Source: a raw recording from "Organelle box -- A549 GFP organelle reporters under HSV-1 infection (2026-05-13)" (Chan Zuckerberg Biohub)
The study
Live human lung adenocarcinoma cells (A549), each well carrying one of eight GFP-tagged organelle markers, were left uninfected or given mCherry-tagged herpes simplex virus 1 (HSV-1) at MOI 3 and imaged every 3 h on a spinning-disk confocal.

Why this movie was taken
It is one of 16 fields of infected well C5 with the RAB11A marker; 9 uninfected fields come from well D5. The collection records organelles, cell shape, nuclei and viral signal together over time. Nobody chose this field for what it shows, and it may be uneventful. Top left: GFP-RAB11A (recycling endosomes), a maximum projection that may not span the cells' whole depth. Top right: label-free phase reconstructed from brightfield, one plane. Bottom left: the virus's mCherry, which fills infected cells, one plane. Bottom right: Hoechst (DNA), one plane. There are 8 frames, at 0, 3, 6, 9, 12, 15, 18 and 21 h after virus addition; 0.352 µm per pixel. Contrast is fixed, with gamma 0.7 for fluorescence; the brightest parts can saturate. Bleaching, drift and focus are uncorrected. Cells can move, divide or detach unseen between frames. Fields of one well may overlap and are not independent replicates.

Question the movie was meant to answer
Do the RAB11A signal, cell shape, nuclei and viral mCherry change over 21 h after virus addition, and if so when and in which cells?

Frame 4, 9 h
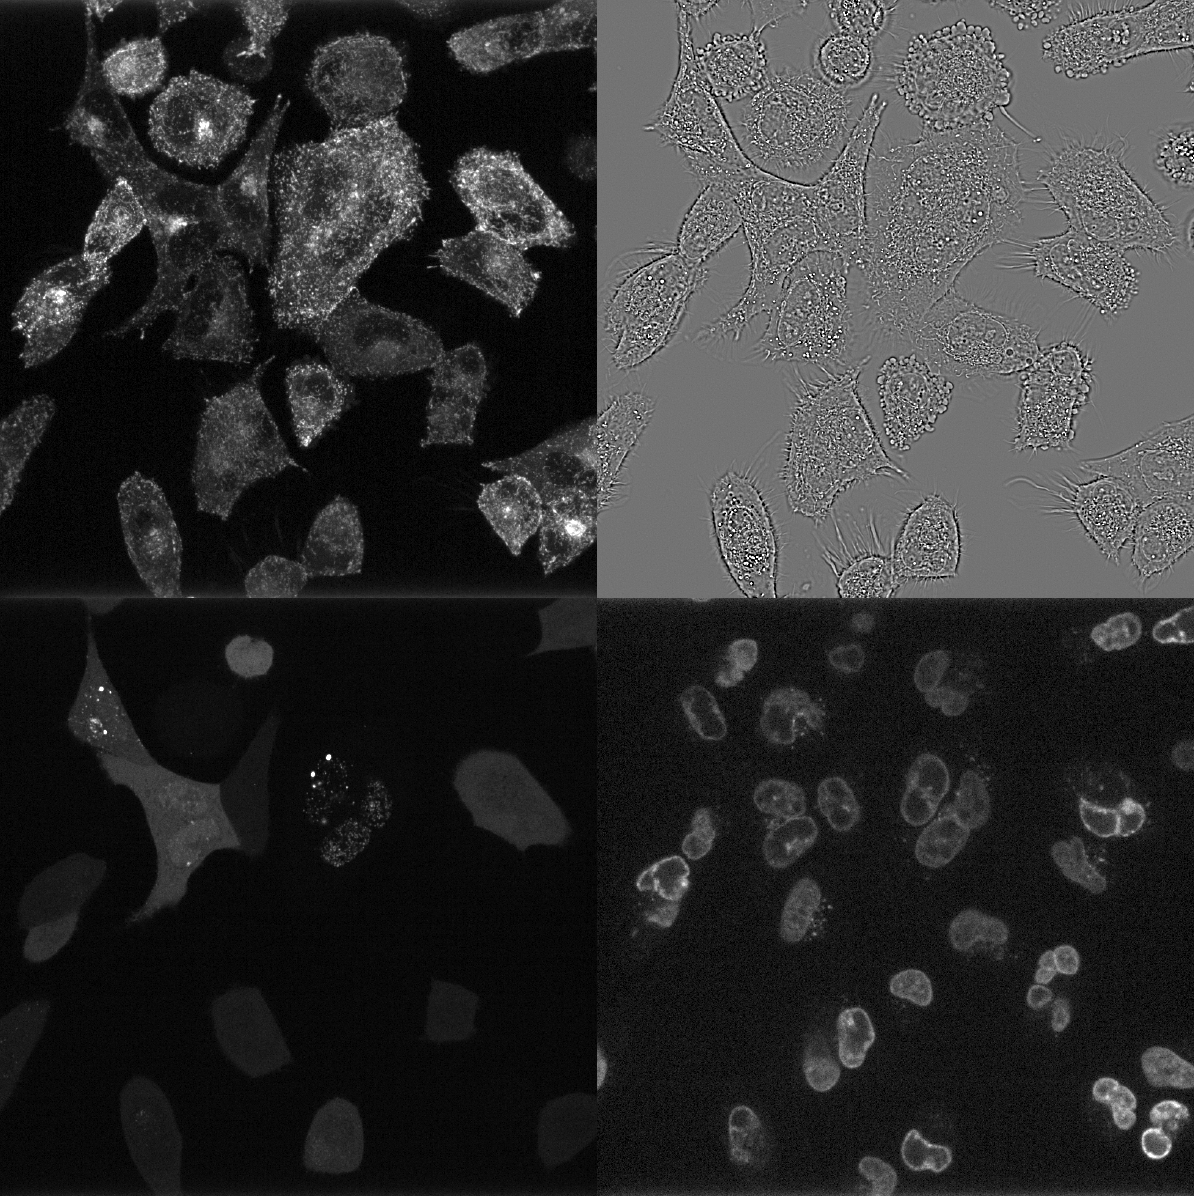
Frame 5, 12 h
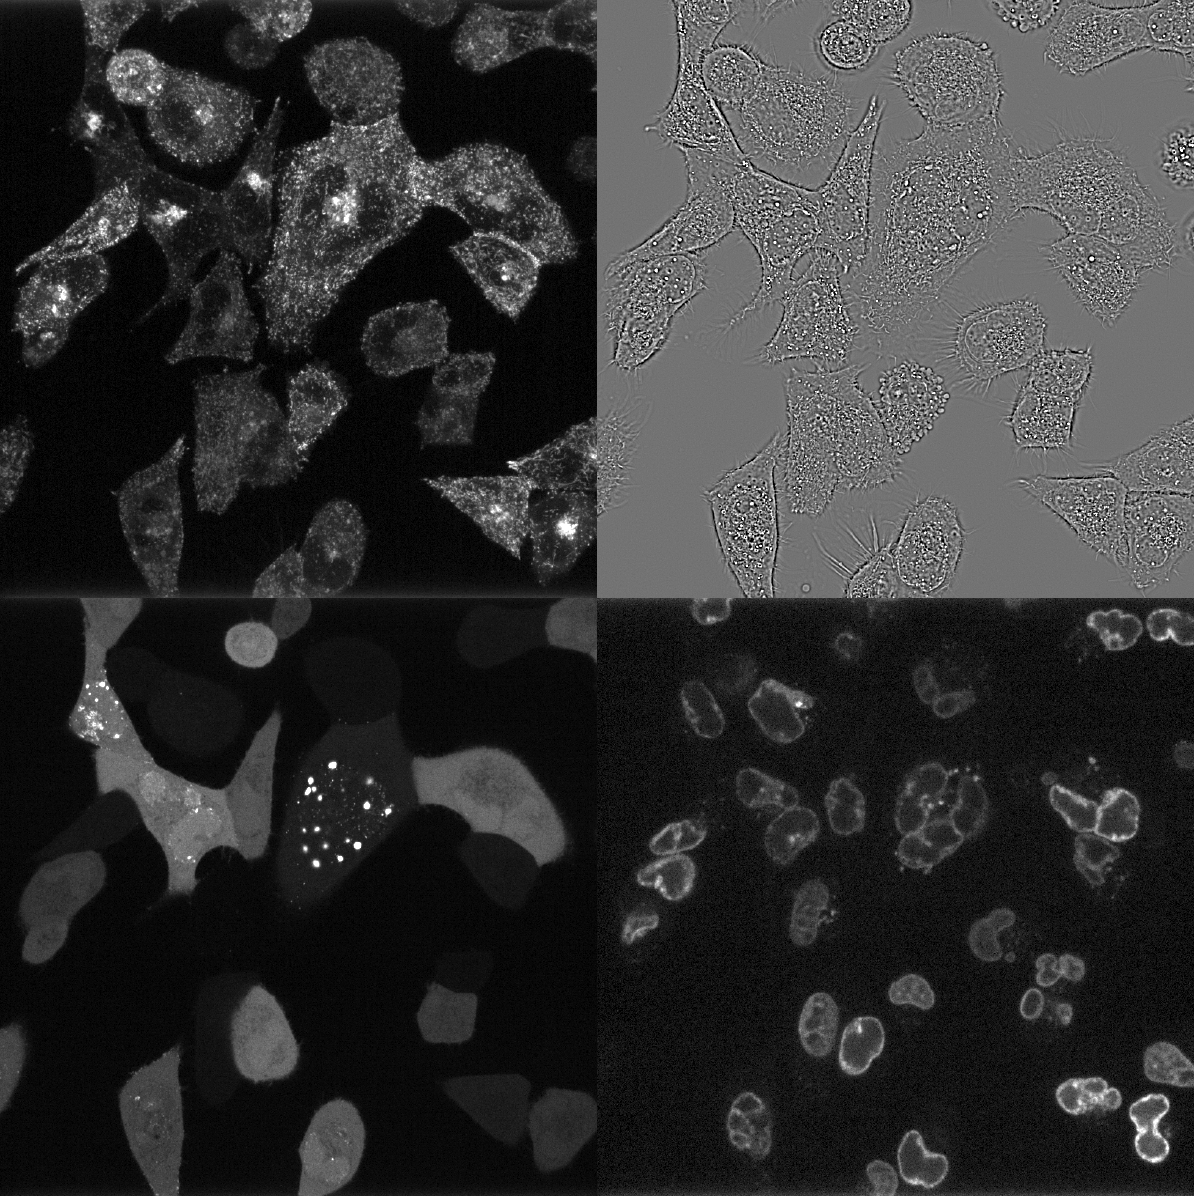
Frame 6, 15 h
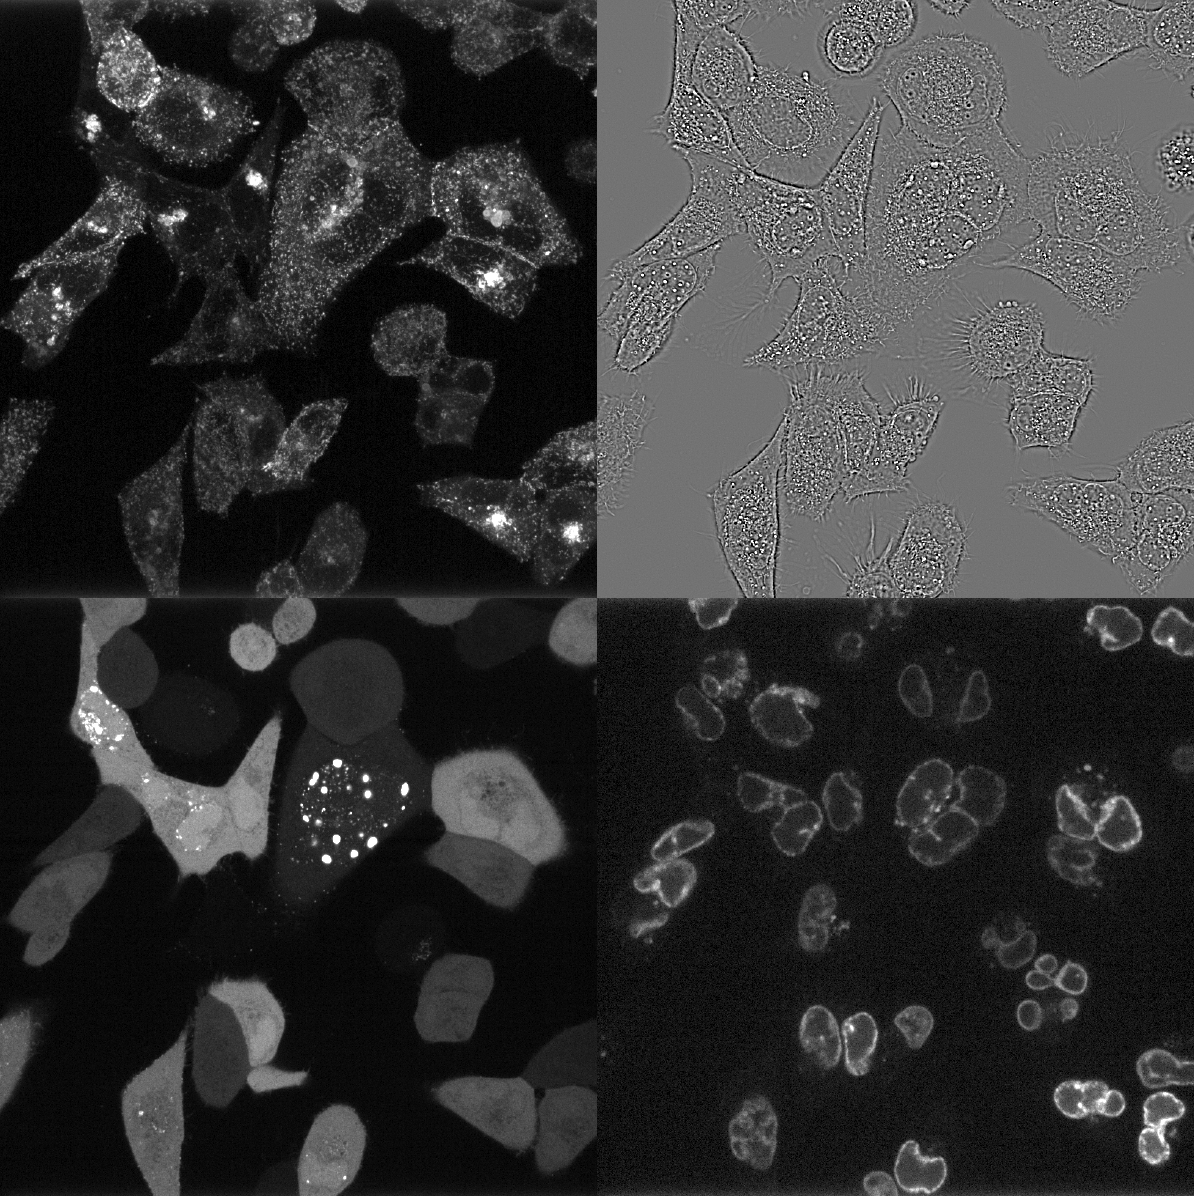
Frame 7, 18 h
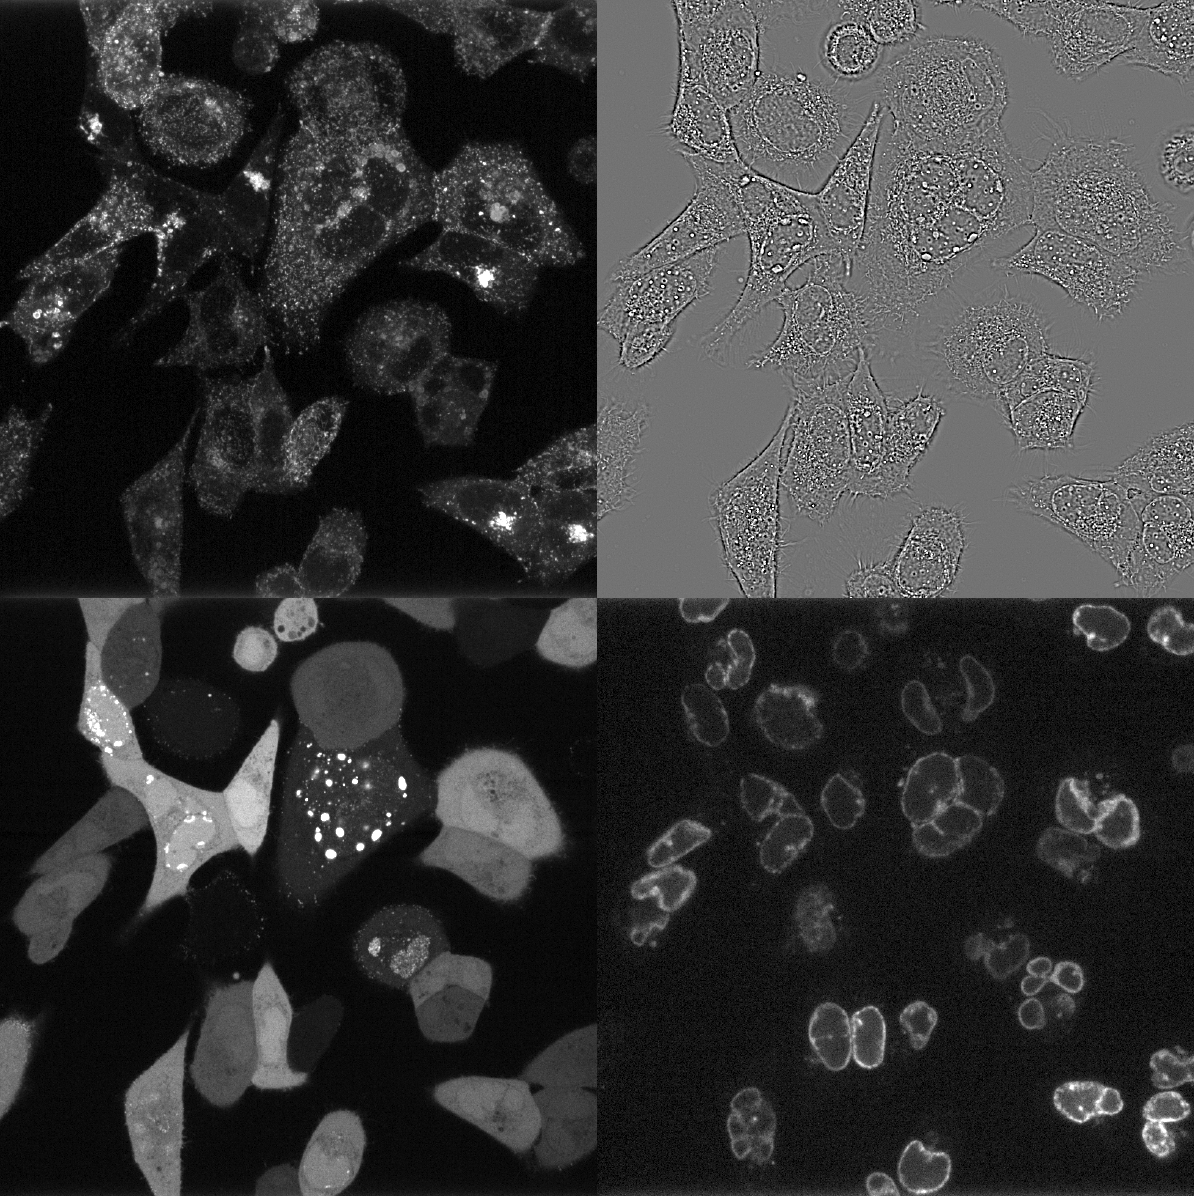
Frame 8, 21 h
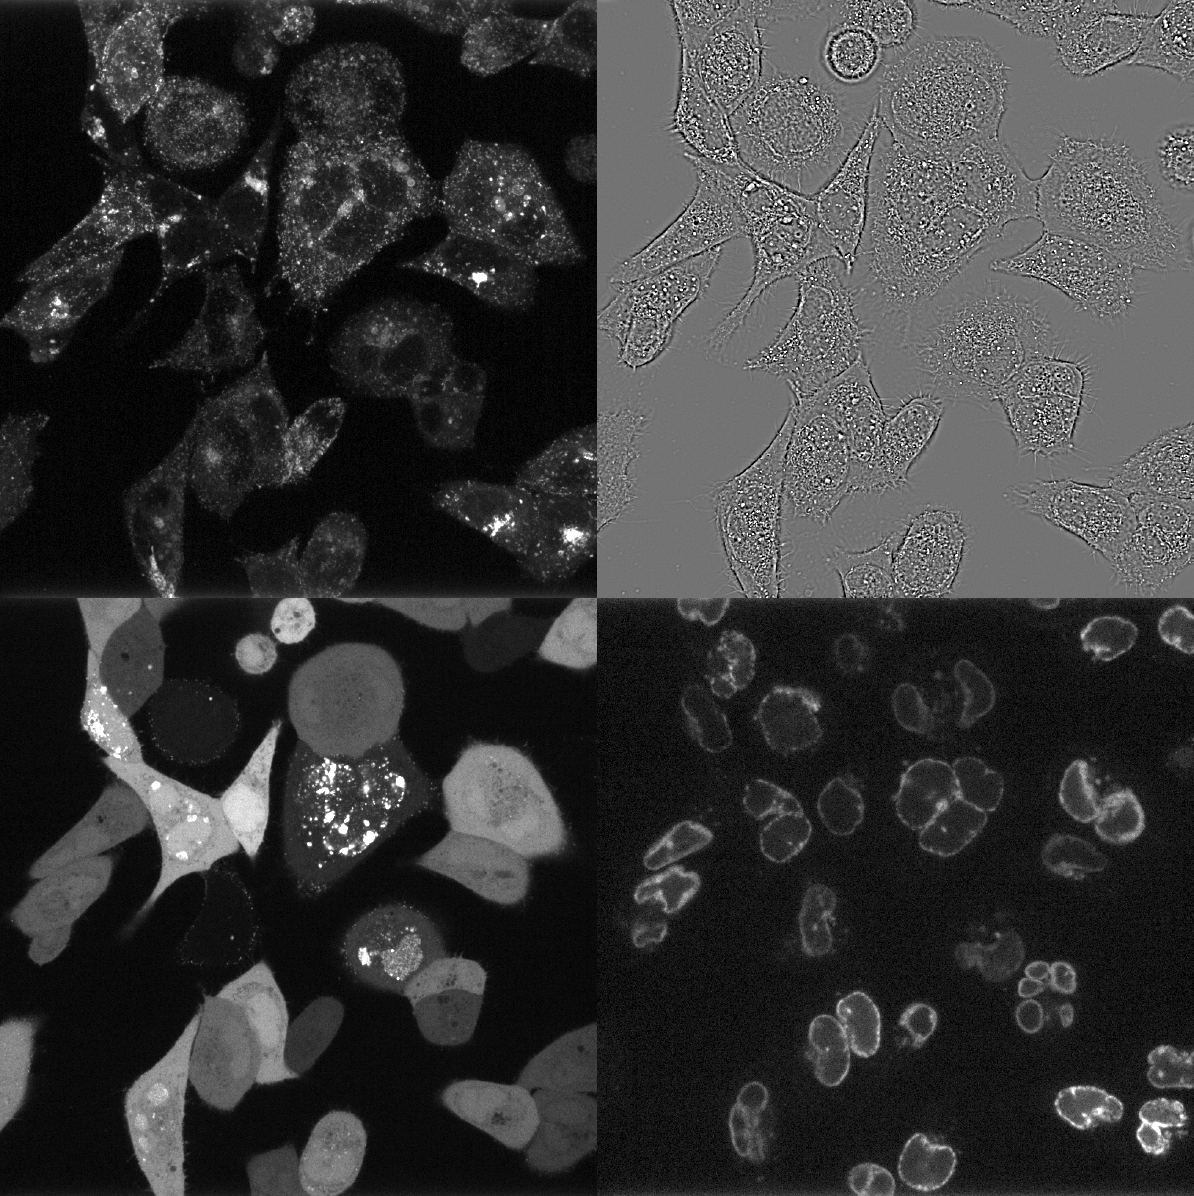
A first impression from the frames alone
Nuclear-focal mCherry appears first in the syncytium and later in one nearby cell, as if the pattern were inherited. Seen: most positive cells fill diffusely. The syncytium shows mainly nuclear foci from 9 h with only weak cytoplasm, and a nearby cell, dark at 12 h, starts the same nuclear pattern at 15 h. Other late responders, such as the round cell touching the syncytium, fill diffusely, so lateness alone does not set the pattern. The upper-left network cell shows both forms. Inference: the stock may hold two reporter forms (for example fused and free mCherry), with the focal form passing to the late cell and the mixed cell co-infected. The 6 h lag is short but not impossible for spread; delayed primary infection or a host-cell state fits too. Two cells cannot establish inheritance.

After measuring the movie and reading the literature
Two mCherry patterns recur, but inheritance is unproven
In cells infected with red-tagged herpes virus, the red signal either fills the whole cell or also collects as bright grains in the nucleus; both patterns occur in all four infected fields examined, but grainy cells did not sit near other grainy cells more often than chance, so passing of the pattern from cell to cell is not shown.

The tests that would settle this (construct sequence, plaque purification, staining for the tagged protein) cannot be run on these movies, and the inheritance test that could be run was not significant.

HSV-1 builds its capsids in the nucleus, so a tag on a capsid component shows nuclear grains whereas free fluorescent protein fills the cell (established knowledge; PMC3432071). The record says only that this virus's mCherry fills infected cells.

Seen: the first reader's observation holds for both named cells. At 9 h the central multinucleate cell has bright nuclear grains with cytoplasm at background, while 19 bright diffuse nuclei in the four fields show only noise-level texture. Of about five focal cells at 9 h, only two clearly have dark cytoplasm. The late round cell is at background through 12 h, shows grains with a faint fill at 15 h, and is bright by 18 h. The uninfected field is blank. mCherry is a single plane, so projection cannot have made the pattern; it could have hidden foci elsewhere.

The split recurs in 3 of 3 other infected fields of the same well; 35 of 168 positive nuclei are strongly focal at 21 h. It is not a simple time course: 14 of 17 nuclei diffuse at 9 h never scored focal, and chromatin margination is similar in both classes. But it is not clean either. Three of those 17 turned focal, 15 of 25 focal tracks began diffuse, the score is continuous later, and from 12 h focal cells have as much or more cytoplasmic mCherry than diffuse ones. The score also under-detects foci in bright cells.

Inferred, untested: two mCherry pools, soluble and structure-bound, in cell-specific ratios, most simply from a mixed or partly recombined stock (about 45%). One fusion virus whose aggregation depends on the host cell is nearly as likely (about 40%), because aggregation of tagged VP26 is known to vary with cell type and progression of infection. Red puncta on the edges of two dim cells suggest released tagged particles, but their nature is unknown.

Inheritance rests on one pair of cells. They adjoin at 9 h in the GFP projection, and a 6 h lag permits spread, but the late cell adjoins a diffuse pair too. Focal cells do not cluster above chance (p 0.16-0.37), and late focal cells are not significantly closer to earlier focal cells (p 0.49). With two focal tracks starting at 15 h or later, this neither supports nor refutes inheritance.

Aggregating capsid fusions (PMC3432071) and unstable fluorescent stocks (PMC4664988) are in print. What remains is the coexistence of the two patterns in this well: mCherry brightness there is not a uniform readout, and the stock's construct should be checked.

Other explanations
1. One clonal fusion virus whose protein aggregates or assembles according to cell state or genome number (about 40%). For: PMC3432071 reports that nuclear aggregation of tagged VP26 depends on cell type and progression of infection; 15 diffuse-to-focal tracks and a continuous score. Against: bright diffuse nuclei with marginated chromatin mostly stay focus-free; the 9 h syncytium has almost no soluble pool.
2. One virus making both free and fused mCherry, or a fusion cleaved to different degrees (about 10%). For: mixed cells. Against: near-zero free form in 2 cells at 9 h. Untested.
3. Infection stage alone (about 4%). Against: margination similar; both patterns start early and late. Partly for: 15 late conversions; at 12 h focal nuclei tend to be less marginated (0.88 vs 0.95, p 0.08).
4. Optical, bleed-through, autofluorescence or projection artefact (about 1%). Against: control blank; GFP lacks the same nuclear foci by eye (not correlated numerically); mCherry is one plane, not a projection.
For the late cell: delayed primary infection is at least as likely as spread; diffuse cells also begin at 15-21 h (16 of 18 late-onset tracks at score threshold 2).

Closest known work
Nearest, PMC3432071 (opened at search terms): XFP-VP26 HSV-1 forms nuclear aggregates whose extent depends on the fluorescent protein, insertion, cell type and stage; tagged VP26 enters secreted virions. Same: nuclear foci from a tagged virus. Differs / left as new: coexistence in one A549 well of focal-with-dark-cytoplasm and whole-cell-diffuse mCherry cells, followed over time; I did not find that in the passages read.
PMC4664988 (opened at search terms): fusions are under selection for reversion and deletion, PRV EGFP-VP26 gave mixed plaque phenotypes, fluorescent cassettes recombine. Same: heterogeneous fluorescent stocks are known. Differs: not focal versus diffuse signal in neighbouring cells.
PMC5161387 (opened at search terms): few HSV-1 genomes initiate replication per cell (mean 3.4 at MOI 10), with stochastic and host-cell variation. Differs: localisation not at issue.
PMC5138200 (opened): mixed NLS-tagged reporter viruses. PMC5977213 (opened): two-colour recombination. PMC5977239 (opened): mentions reversion of fusion viruses to non-fluorescent forms.

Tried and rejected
- Clustering: focal-focal pairs 45-110 px apart, 26 vs 21.2±4.4 permuted (15 h, p 0.16) and 25 vs 21.5±4.1 (21 h, p 0.23); stricter threshold 14 vs 12.5 (p 0.37) and 13 vs 11.4 (p 0.35); main field 0-3 pairs. Not significant. Nuclei sharing a cell are pseudo-replicates only partly removed by the 45 px cut.
- Distance to the nearest earlier focal nucleus for onset at 12 h or later: 132 px focal (n=10) vs 146 px diffuse (n=37), p 0.49; stricter 123 (n=5) vs 146 (n=39), p 0.39. Only 2 focal tracks start at 15 h or later, so power is low.
- Focal cells having less cytoplasmic mCherry: 2.2 vs 6.5 at 9 h (p 0.014), but 4 of the 8 focal pieces are one syncytium, so that p is overstated. Reversed from 12 h: 23.9 vs 14.6 (p 0.012), 37.4 vs 25.6 (p 0.08), 47.5 vs 26.8 (p 0.017), 57.3 vs 31.5 (p 0.043). This goes against two mutually exclusive forms.
- Hoechst rim, median focal / bright diffuse / negative: 9 h 1.20/0.94/0.80; 12 h 0.88/0.95/0.82; 15 h 1.06/1.09/0.77; 21 h 0.88/0.95/0.74. The metric separates infected from negative nuclei, weakly for focal nuclei at 12 h; a coarse stage marker.
- Artefacts: gamma was undone; saturation and brightness-scaled threshold hide foci in bright cells; a single plane can miss foci; frames are 3 h apart; nearest-neighbour tracking may swap identities. None creates foci at 9 h in cells with dark cytoplasm.
- First rim script crashed; rerun as a check. Numerical mCherry-GFP correlation was not run.

